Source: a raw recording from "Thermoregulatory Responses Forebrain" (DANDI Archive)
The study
Two-photon imaging of the forebrain of head-fixed larval zebrafish, one plane at a time, while a laser warms them in a randomly fluctuating wave and the tail is tracked. It concerns thermoregulatory responses.

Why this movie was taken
It is one of many recordings across planes and fish, not chosen for its content, and may be uneventful. Fish: 5 days old, mitfa -/-; elavl3-H2B:GCaMP6s +/-; vglut2a-mCherry +/-. Horizontal plane 9 of 30, ventral forebrain; neighbouring midbrain, autofluorescent skin and eyes may be included. Left: green, nuclear GCaMP6s in nearly all neurons, brightening slowly with activity; magenta, a still mean image of mCherry in glutamatergic neurons. Right: GCaMP6s rise above each pixel's 30th percentile, noise-scaled; fine speckle is photon noise, and edges can flash with movement. Pixels 1 µm. 150 frames, 0-250 s, about 1.7 s apart, each averaging four raw frames, with temporal and spatial smoothing; no motion or bleaching correction. Excerpt: raw frames 129-728 of 1182. Temperature: 24.2-27.3 °C; about 24.2-24.7 until 28 s, peaks near 44, 64 and 92 s, low near 156 s, peaks near 172 and 216 s, 25.8 at the end. Tail movements (s): 36-40, 63, 81-83, 90, 154, 166-170, 191-193, 224.

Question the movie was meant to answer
Does neuronal activity in this plane change with temperature or tail movements, and if so where and when?

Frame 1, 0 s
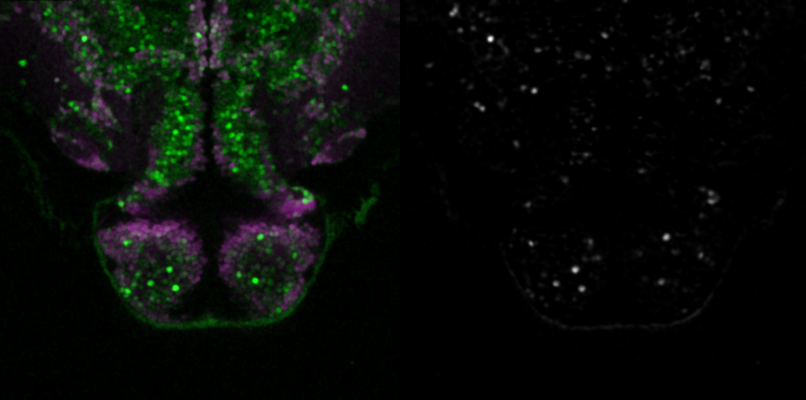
The larval zebrafish, an ectotherm, controls its body temperature mainly by moving, so its brain must turn warmth into changes in swimming. In other larval work, heat-sensitive trigeminal neurons feed hindbrain and forebrain cells that encode temperature or its change, some with rising and some with falling activity. The laser wave probes which neurons here follow heat and which follow tail movements. Nuclear GCaMP6s reports calcium entering the nucleus after firing, so responses should build and fade over seconds.

Two rounded lobes at the front, probably telencephalon, carry dense vglut2a-mCherry along their posterior borders. Behind their outer corners lie two small mCherry-rich masses, one of them a ring of nuclei around a dark core. These are probably the lower tips of the habenulae, whose neurons surround neuropils (PMC5670518). Farther back, paired cell columns flank the midline, probably thalamic diencephalon. They have little mCherry except at their edges, so many of their neurons are probably inhibitory, though lacking vglut2a does not prove it.

At 0 s the fish is in the cool baseline and the tail is still. Activity looks sparse and unsynchronised: a few nuclei in the front lobes, part of the ring and scattered cells farther back stand above their own baseline. The columns are bright in raw GCaMP but nearly silent in the rise map, so that brightness mostly reflects resting signal or expression. One frame cannot link any cell to temperature.

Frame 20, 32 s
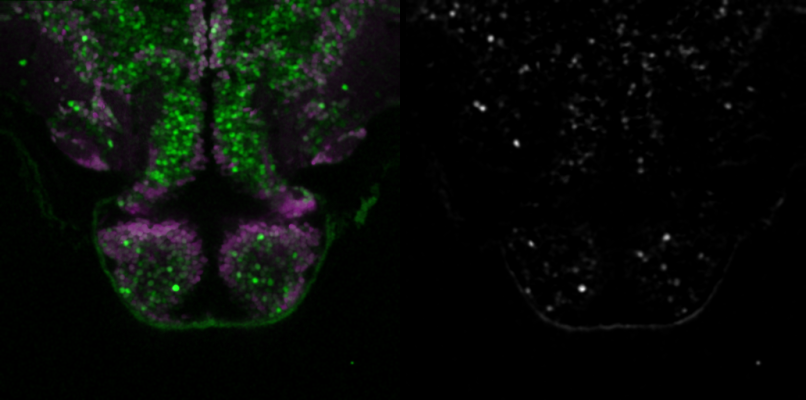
Through the cool baseline the front lobes fire spontaneously, with individual neurons taking turns. A few nuclei near the outer margins of both lobes rise around 10 s and have mostly faded by 17 s, while others persist or wane. With temperature nearly flat and the tail still, this is ongoing activity rather than a response.

The first neurons to change together lie along the medial edges of both diencephalic columns. They are dim until about 20 s, rise from 22 s and peak near 27-28 s, as the temperature slips from 24.7 to 24.4 °C, then weaken by 32 s as warming starts. The ring, probably habenula, does the reverse, losing its signal between 22 and 30 s. The tail is still, so swimming cannot be the trigger. A response to slight cooling is possible, but one dip of 0.3 °C is thin evidence, and the skin edge brightens from about 28 s, so a small focal shift is a rival.

One nucleus lateral to the columns appears by 27 s and is stronger at 32 s. It starts at or just before the heat onset and may simply be spontaneous. The rest of the columns change little until 32 s, when weak, scattered rises begin, before any tail movement.

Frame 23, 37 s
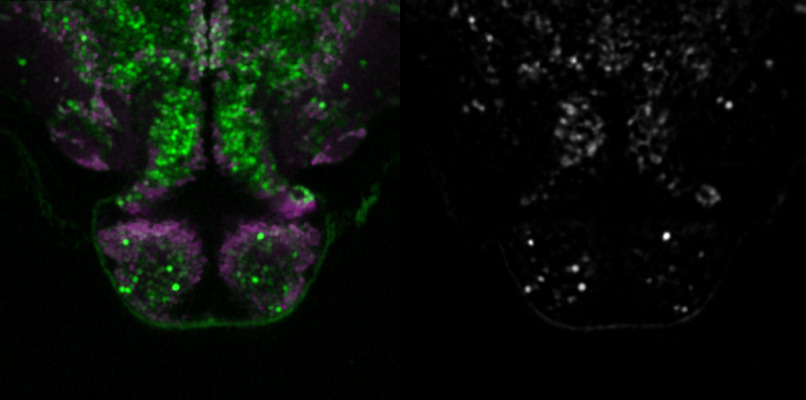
Neurons in both diencephalic columns now rise together as the fish warms toward its 44 s peak. The rise builds gradually from about 33 s, is clear by 35 s and strongest at 37 s, when whole-column GCaMP is roughly 30-50% above baseline, and cells behind the columns join in. It starts before the 36 s tail movement, which favours warming or a pre-movement state over swimming as the trigger, although temporal smoothing blurs the order and the movement may add to the 37 s signal.

The ring beside the front end of one column, probably habenula, which had faded by 30 s, lights up again by 35 s and surges by 37 s. A fainter group answers on the other side, so the weaker signal there could reflect true habenular asymmetry or a tilted plane.

The whole area of each column brightens, the skin edge does not brighten further and front-lobe nuclei stay in place, so a focal shift cannot explain the surge, though it may add local changes. The medial-edge neurons that rose during the earlier dip are not the leaders here. The front lobes show individual cells rising, not yet a strong shared surge. The lateral nucleus noted at 32 s faded by 35 s despite continued warming, so it was probably spontaneous.

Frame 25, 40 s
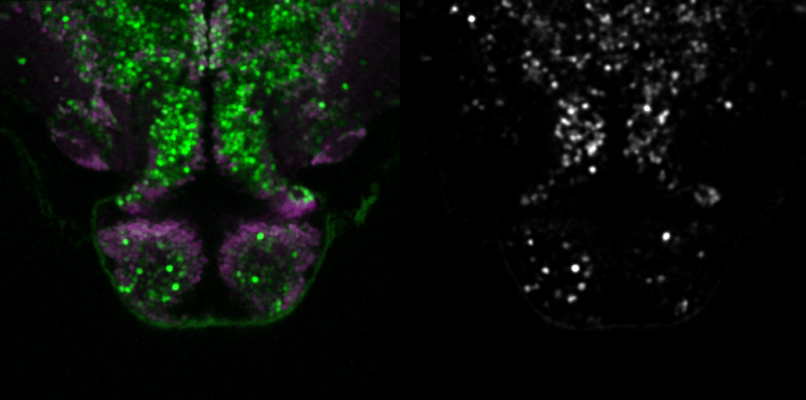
Both diencephalic columns are still gaining activity as warming and the tail bout (36-40 s) continue, so 37 s was not their peak. The rise is becoming more selective: the diffuse web of weak signal resolves into distinct nuclei, some climbing steeply and others barely changing. One neuron at the front tip of the column opposite the ring goes from near baseline to bright by 40 s. More scattered cells behind the columns join too.

This looks like a recruited subset rather than uniform excitation. Since heat and swimming now overlap, and nuclear calcium integrates over seconds, either or both could drive it. Part of the sharpening may be refocusing, because raw nuclei also look crisper and the skin edge dims.

The ring of cells holds or weakens slightly, so it probably follows different input or kinetics. In the front lobes, one neuron strengthens while a lateral one fades, continuing their individual turns.

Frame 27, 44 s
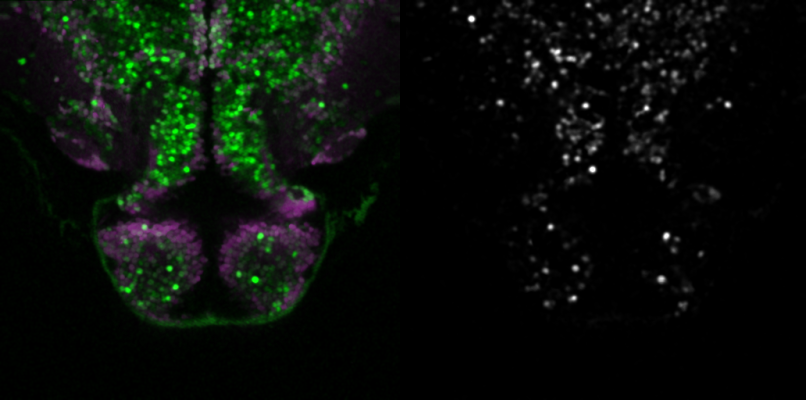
Most neurons in both diencephalic columns are now losing activity even though the fish is reaching its 44 s temperature peak. Whole-column signal falls from about 73% above baseline at 40 s to about 41% by 44 s, so the group does not simply follow absolute temperature. Sensitivity to the rate of warming, which peaked near 34-36 s, adaptation, or a response to the tail bout that ended at 40 s would all fit. The skin edge also fades in the rise map, so a small focal change may contribute.

The fade is selective. The front-tip neuron stays bright, as does one near the back of the same column. A cluster behind that column goes the other way: its neurons roughly double between 40 and 45 s, and a weaker set behind the opposite column stays high. These cells climb with temperature after the bout has ended, so they could follow warmth itself; slow calcium clearance alone would not make them climb. The ring fades with the columns.

In the front lobes, one neuron in the mCherry-rich posterior border, possibly glutamatergic, appears at 42 s and brightens by 44 s. A neuron in the other lobe strengthens while others wane, so turn-taking continues.

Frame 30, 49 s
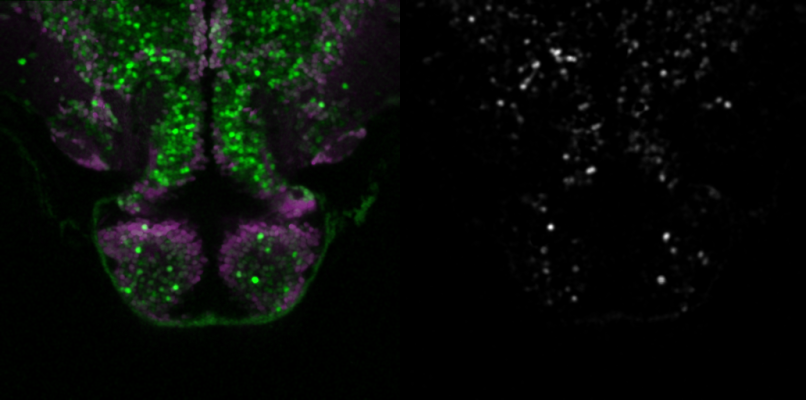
Activity in both diencephalic columns is dying away, and most of their neurons are weak by 47 s and change little by 49 s. The tail is still and the 44 s heat peak has passed. The decline began before that peak and ran over several seconds, as expected if nuclear calcium were clearing after a drive that ended around 40-42 s. This fits a response to the tail bout or to the rate of warming, and cooling may only add to it.

The cluster behind the column opposite the ring reaches its maximum at about 45 s and is still about three quarters as strong at 50 s, with a short row of cells at its lateral edge. A weaker set behind the other column also outlasts the columns. The temperature is still about 26.8 °C, so these neurons may be reporting warmth rather than the ended bout.

The front-tip neuron that stayed bright at 44 s now dims. It and a few other column nuclei also become elongated at 47 s, suggesting slight local displacement, so part of the columns' loss may not be neural. Front-lobe nuclei stay in place: the posterior-border neuron remains bright while several others fade.

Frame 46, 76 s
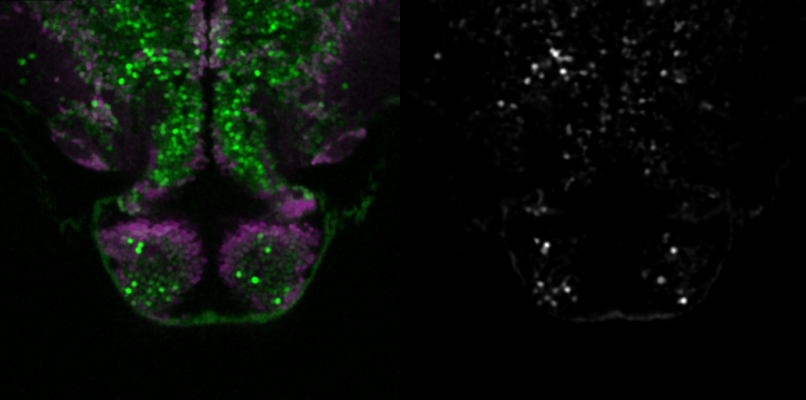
The diencephalic columns fall quiet by 54-57 s, then respond weakly around the second heat peak. Faint rises spread through both columns at 62 s and are clearest near 65-67 s, about a quarter to a third as strong as at 40 s. Both episodes coincide with warming and a tail movement (here at 63 s), so the repeat supports a real link without separating the causes.

The ring recovers from about 60-62 s, with a matching group on the opposite side, as expected if these are the paired habenulae. The cluster behind one column, and more weakly cells behind the other, dips to a low near 60 s, just after the temperature trough at 57 s, and climbs to a second maximum at about 71 s, after the 64 s peak. A delayed readout of temperature explains this better than slow recovery from a bout.

Medial-edge neurons of both columns rise twice, at about 52-58 s and from 72 s, each time as the fish cools with the tail still. The skin outline is faint during the first rise, so a focal shift is unlikely there; it brightens with the second, which is less secure.

In the front lobes, a tight group at one front outer margin flares at 62 s and subsides by 70 s; its trigger is unclear.

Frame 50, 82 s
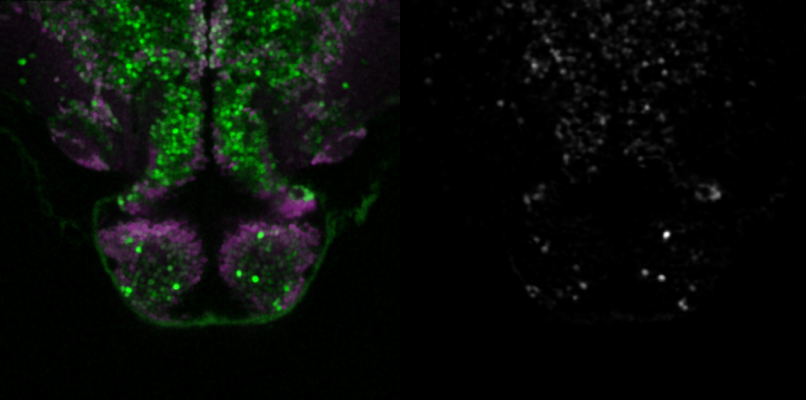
Neurons in both diencephalic columns and the ring, probably habenula, become active together again, for the third time alongside a tail bout (81-83 s). The ring begins to rise at about 79-81 s, and by 82 s weak rises fill both columns, with the smaller group opposite the ring joining in. The fish has been rewarming since 76 s toward its 92 s peak, but slowly, at under 0.1 °C per second. Heat and swimming remain confounded, yet this abrupt column onset fits a movement-related signal better than gradual warming would. Displacement during the bout is a rival: column nuclei change pattern and the ring appears more complete around its core.

The medial-edge rows that rose while the fish cooled lose ground as the bout begins. The cluster behind one column fades steadily from about 72 s, before the bout and in step with the preceding fall in temperature.

In one front lobe, a posterior-border neuron climbs from 79 s as its neighbour fades. Other nuclei there hold position, so this looks like genuine turn-taking.

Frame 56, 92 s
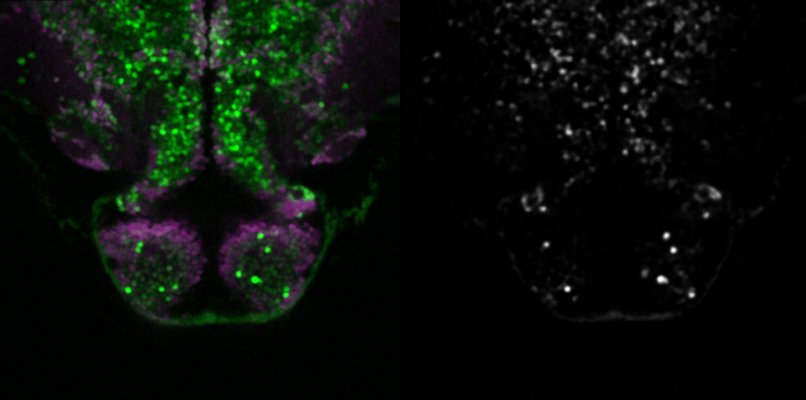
The columns' third response peaks and decays while the fish is still warming toward 92 s. Their neurons strengthen through 84-86 s, just after the 81-83 s bout, to about a third above baseline on the stronger side, and most are fading by 87-89 s. One especially bright column neuron follows the same course. The warming is slow and steady throughout, so a burst linked to the bout, with slow calcium clearance, explains this rise and fall better than absolute temperature or warming rate.

The cluster behind one column behaves differently. It bottoms at about 85 s, after the 76 s temperature trough, and climbs again as the fish nears its heat peak.

A further pattern emerges at 91-92 s, around the 90 s bout and the heat peak. Cells behind the columns and beside the midline rise most, with only some column nuclei recovering. The ring and the group opposite, which now also encloses a dark core, both brighten strongly, supporting a paired, habenula-like structure.

This later change is less secure, because the skin outline brightens from 89 s and raw column nuclei change pattern. New front-lobe neurons at 91-92 s, as others dim, could reflect displacement as well as turn-taking.

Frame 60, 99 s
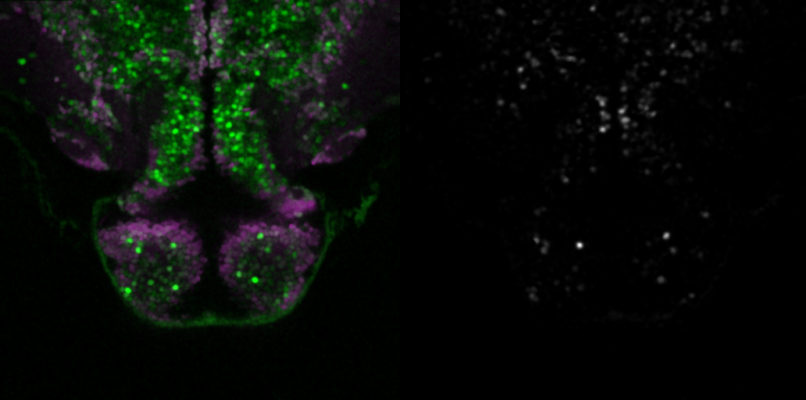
Cooling begins, and the forebrain's warm-phase activity gives way. Cells behind the columns, the column nuclei and both rings hold or change modestly until about 94-96 s, then most fade by 99 s. Part of this is tissue settling back: the skin outline, which has no neurons, flares until 94-96 s and fades with them, and raw nuclear patterns briefly change in both columns and front lobes. No tail movement is recorded then. Calcium clearing after the bout and heat peak probably adds to the loss.

The rings, probably habenulae, nearly vanish in raw signal too. Displacement may account for the abruptness, but falling temperature is a rival, because the ring also dimmed during earlier cooling, at 22-30 s and 50-58 s.

Against this fade, short rows of neurons along the medial edges of both columns strengthen from about 93 s and keep rising after the tissue settles. The same edges rose during the earlier cooling phases, so falling temperature is the likeliest cause, although the shift makes this single onset less clean. One front-lobe neuron appears at 97 s and is bright by 99 s, with the same ambiguity, while the posterior-border neuron opposite persists.

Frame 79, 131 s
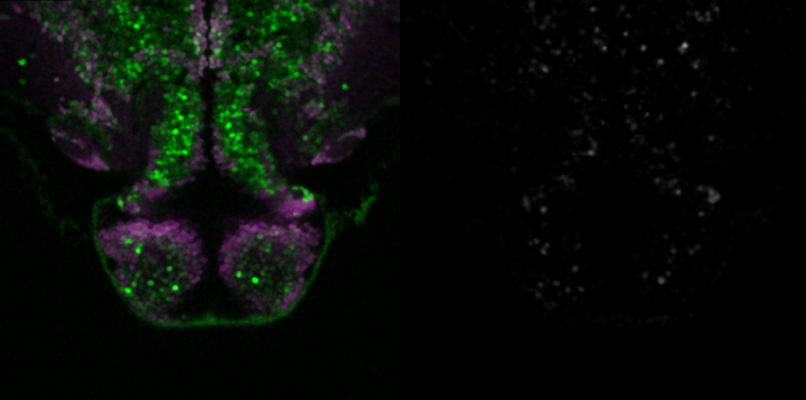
Neurons along the medial edges of both diencephalic columns build a shared, bilateral rise without any tail movement. The rows seen at 99 s strengthen to a maximum near 107 s while the temperature falls from 26.4 to 25.3 °C, decline slowly on the 25.3 °C plateau, and are nearly gone by 126-131 s, after the fish rewarms to 25.8 °C. Neighbouring column nuclei keep their pattern from 102 to 107 s and the skin outline stays faint, so displacement is an unlikely cause. These neurons were dim during the still colder first 20 s, so they respond to falling temperature rather than to cold itself, and fade when it stops falling.

Both rings, probably habenulae, do the reverse: they stay dark from 101 to 112 s and return by 124-127 s with the rewarming and no bout. Their signal therefore does not require swimming.

The front lobes hold cells of both kinds. Two neurons in one lobe stay bright from about 104 to 121 s and dim by 128 s, like the medial rows, and the lateral neuron beside one column rises near 105-115 s. A neuron in the other lobe goes dark during the cooling and returns with rewarming. A cluster at that lobe's front margin flares at 109 s, dips, and partly recovers at 121 s.

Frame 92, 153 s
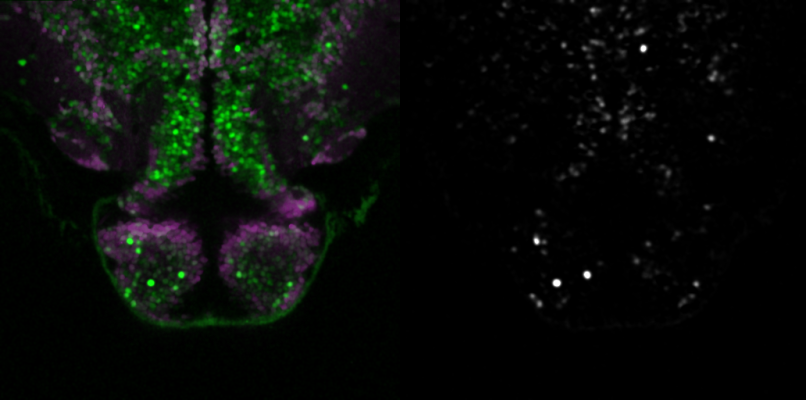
Cooling-related activity returns as the fish falls toward the 156 s low with a still tail. Medial-edge neurons of both columns rise by 137-141 s, weaken near 147 s after the temperature ticks up to 25.0 °C, and rise again at 151-154 s as it drops to 24.2 °C. The rings, probably habenulae, stay dark. Nuclei in the outer parts of the columns keep their pattern between 126 and 139 s, so this is selective activity rather than a new plane. Having now followed several separate falls, the medial rows are better explained by cooling than by drift.

Two isolated neurons climb slowly. One lateral to the columns rises from 134 s and stays raised, as it had at 105-115 s in the previous cooling; one behind the columns brightens gradually from 138 s to 153 s. Cooling could drive both, though single cells could also be spontaneous.

In one front lobe, the two neurons active in the last cooling come back by 136 s and stay bright in place. A third appears abruptly at 153 s, perhaps spontaneously. In the other lobe, a neuron disappears at 138-141 s, partly returns near 146 s and wanes at 153 s, while a marginal neuron does the opposite. These opposite courses track the small reversal in temperature, so warm- and cool-favouring neurons are likelier than plane shifts.

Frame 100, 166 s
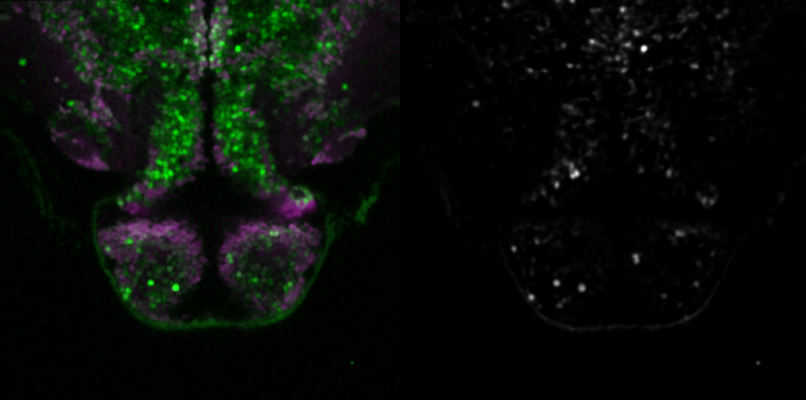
Neither the 154 s tail movement nor the slow start of rewarming triggers the broad column response seen earlier. Column signal reaches only about 10% above baseline at 156-158 s and stays weak to 164 s. Rewarming so far is slight, from 24.2 to about 24.6 °C, so this says little about steep warming, but the 154 s bout shows that swimming alone does not suffice when the fish is cold. The medial-edge rows fade as the temperature turns upward, as expected of cooling-driven cells. At 164-166 s warming steepens: the ring, probably habenula, and cells around the midline behind the columns begin to rise, and by 166 s, as the next bout begins, faint rises spread through the columns.

A small cluster at the front end of one column brightens steadily from 158 to 164 s and persists, with a weaker counterpart opposite. Warming could recruit it, but the skin outline brightens too, so displacement may reveal these cells.

The isolated neuron behind the columns stays active through this slight rewarming, while the lateral one fades. In the front lobes, a marginal cluster flares at 158 s and then wanes. The neuron that appeared abruptly at 153 s is gone by 159 s, but the two steady neurons persist to about 163 s before dimming, and a different nucleus appears by 166 s.

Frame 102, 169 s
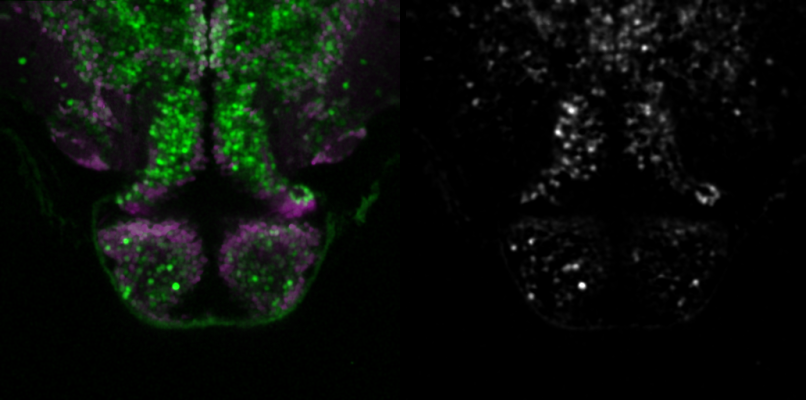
Neurons in both diencephalic columns fire together for the fourth time alongside a tail bout (166-170 s). The faint rises of 166 s strengthen at 168 s and resolve into many bright nuclei by 169 s, more strongly in the column opposite the ring, while cells around the midline behind them rise by some 70%. This stepwise build-up fits nuclear calcium accumulating during sustained firing. The bout does not arrive alone: the temperature, almost flat until 164 s, now climbs at about 0.2 °C per second, as steeply as before the first surge. Movement and fast warming therefore start together here and cannot be separated; they may also act jointly, or warming may trigger both.

Other cells change in the directions that warming predicts. The ring, probably habenula, becomes bright and complete. The medial-edge neurons stay dim, and the two front-lobe neurons that were bright through the cooling drop out by 168 s.

Displacement probably contributes: the tissue slides by about 1-2 µm during the bout, and the skin outline fades. A nearby front-lobe pair and a posterior-border neuron emerge by 169 s. The front-end cluster that rose during the slow rewarming loses its brightest cells, so it does not simply follow rising temperature, unless it has moved out of the plane.

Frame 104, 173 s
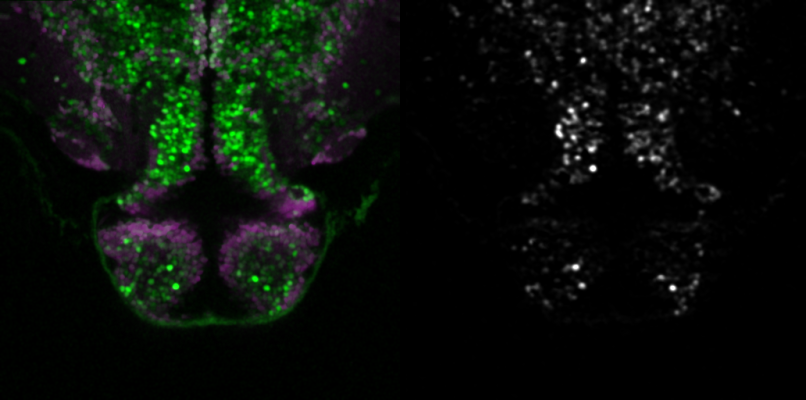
A subset of neurons in both diencephalic columns keeps gaining activity just after the bout ends at about 170 s. The columns as a whole reach their maximum at 171-173 s, about 50-70% above baseline. Both the bout and the steepest warming ended a few seconds earlier, as they had before the 40 s maximum, so the two large surges fit either drive and separate neither. Activity outlasting them by 1-3 s fits slow nuclear calcium or continued firing.

The gain is selective. In the column opposite the ring, a neuron at the front medial end climbs from weak at 169 s to among the brightest by 171-173 s, and neurons along the lateral edge strengthen while neighbours change little. The same front-tip position brightened at 40 s, so this is probably one cell recruited again.

The cluster behind this column, which stayed warm-phase active earlier, is only now beginning to rise, later than the columns. The ring and midline cells behind the columns fade slightly. Raw nuclei also sharpen, so refocusing may add to the contrast.

The front lobes share weakly in this surge, brightening by about 15-20% overall. One neuron on the ring side becomes bright by 173 s, while in the other lobe a steady neuron dims as its neighbour persists.

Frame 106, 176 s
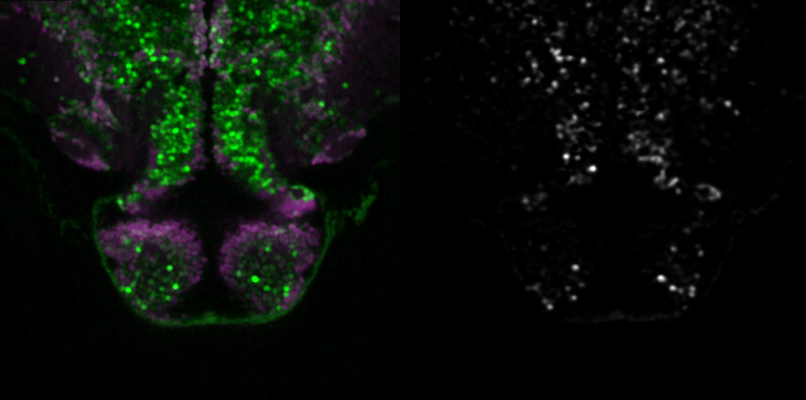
Activity in both diencephalic columns is now subsiding, about 3-6 s after the bout ended, while the temperature holds at 26.5 °C. Steady warmth does not sustain them, so calcium is probably clearing after a drive linked to the bout, to fast warming, or to both. After the slow-warming bout at 81-83 s the columns also fell while temperature was still rising, which makes a movement contribution likely.

The decline is uneven. In the column opposite the ring, the lateral-edge neurons fade fastest, while the front medial neuron stays bright and one lateral to it holds out, much as a front-tip neuron outlasted its neighbours at 44 s.

Behind this column, the cluster that was active near the earlier heat peaks climbs steeply as the columns fall, from near baseline at 171 s to about 160% above it at 176 s, and a weaker set behind the other column is raised as well. Arriving seconds after the temperature, bilaterally and with the tail now still, this looks like a delayed warmth signal.

Displacement probably adds to the columns' loss: nuclei in the ring-side column look stretched and the front skin outline brightens. In the front lobes, one ring-side neuron emerges at 174 s and strengthens as its neighbour dims, and a marginal neuron opposite brightens, through turn-taking or this shift.

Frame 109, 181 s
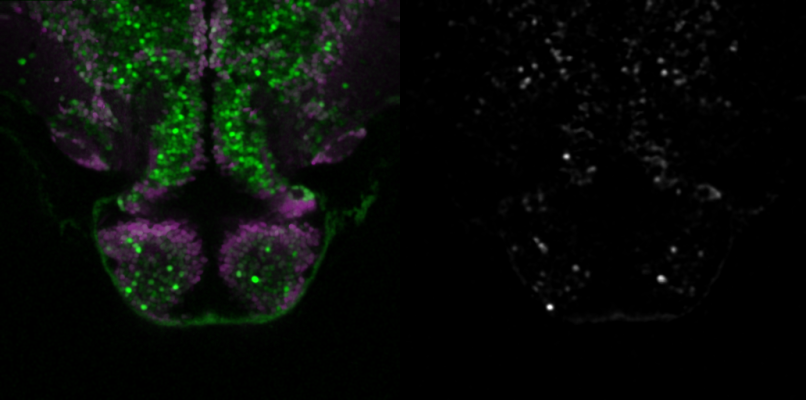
Both diencephalic columns are returning toward rest in a still fish that is cooling. Their shared rise falls smoothly through 178 and 180 s to a faint web by 181 s, about 11 s after the bout. This gradual, bilateral decline fits nuclear calcium clearing after a drive that has ended, though cooling could contribute. Raw column nuclei still look stretched, so slight displacement may also weaken the signal.

Decay differs between neighbours. In the column opposite the ring, the front medial neuron fades steadily, but the one lateral to it is still bright at 181 s, suggesting continued firing or slower clearance. The cluster behind this column is also fading by 180-181 s as the temperature drops from 26.5 to 25.8 °C, so its later peak and later fall both follow temperature better than the bout; a few cells beside it persist.

The front lobes do not share this fall closely. One neuron at the front margin brightens from 178 s and stays strong, while a lateral pair in the same lobe appears at 180-181 s. These could be local turn-taking, or the pair could be responding to the cooling.

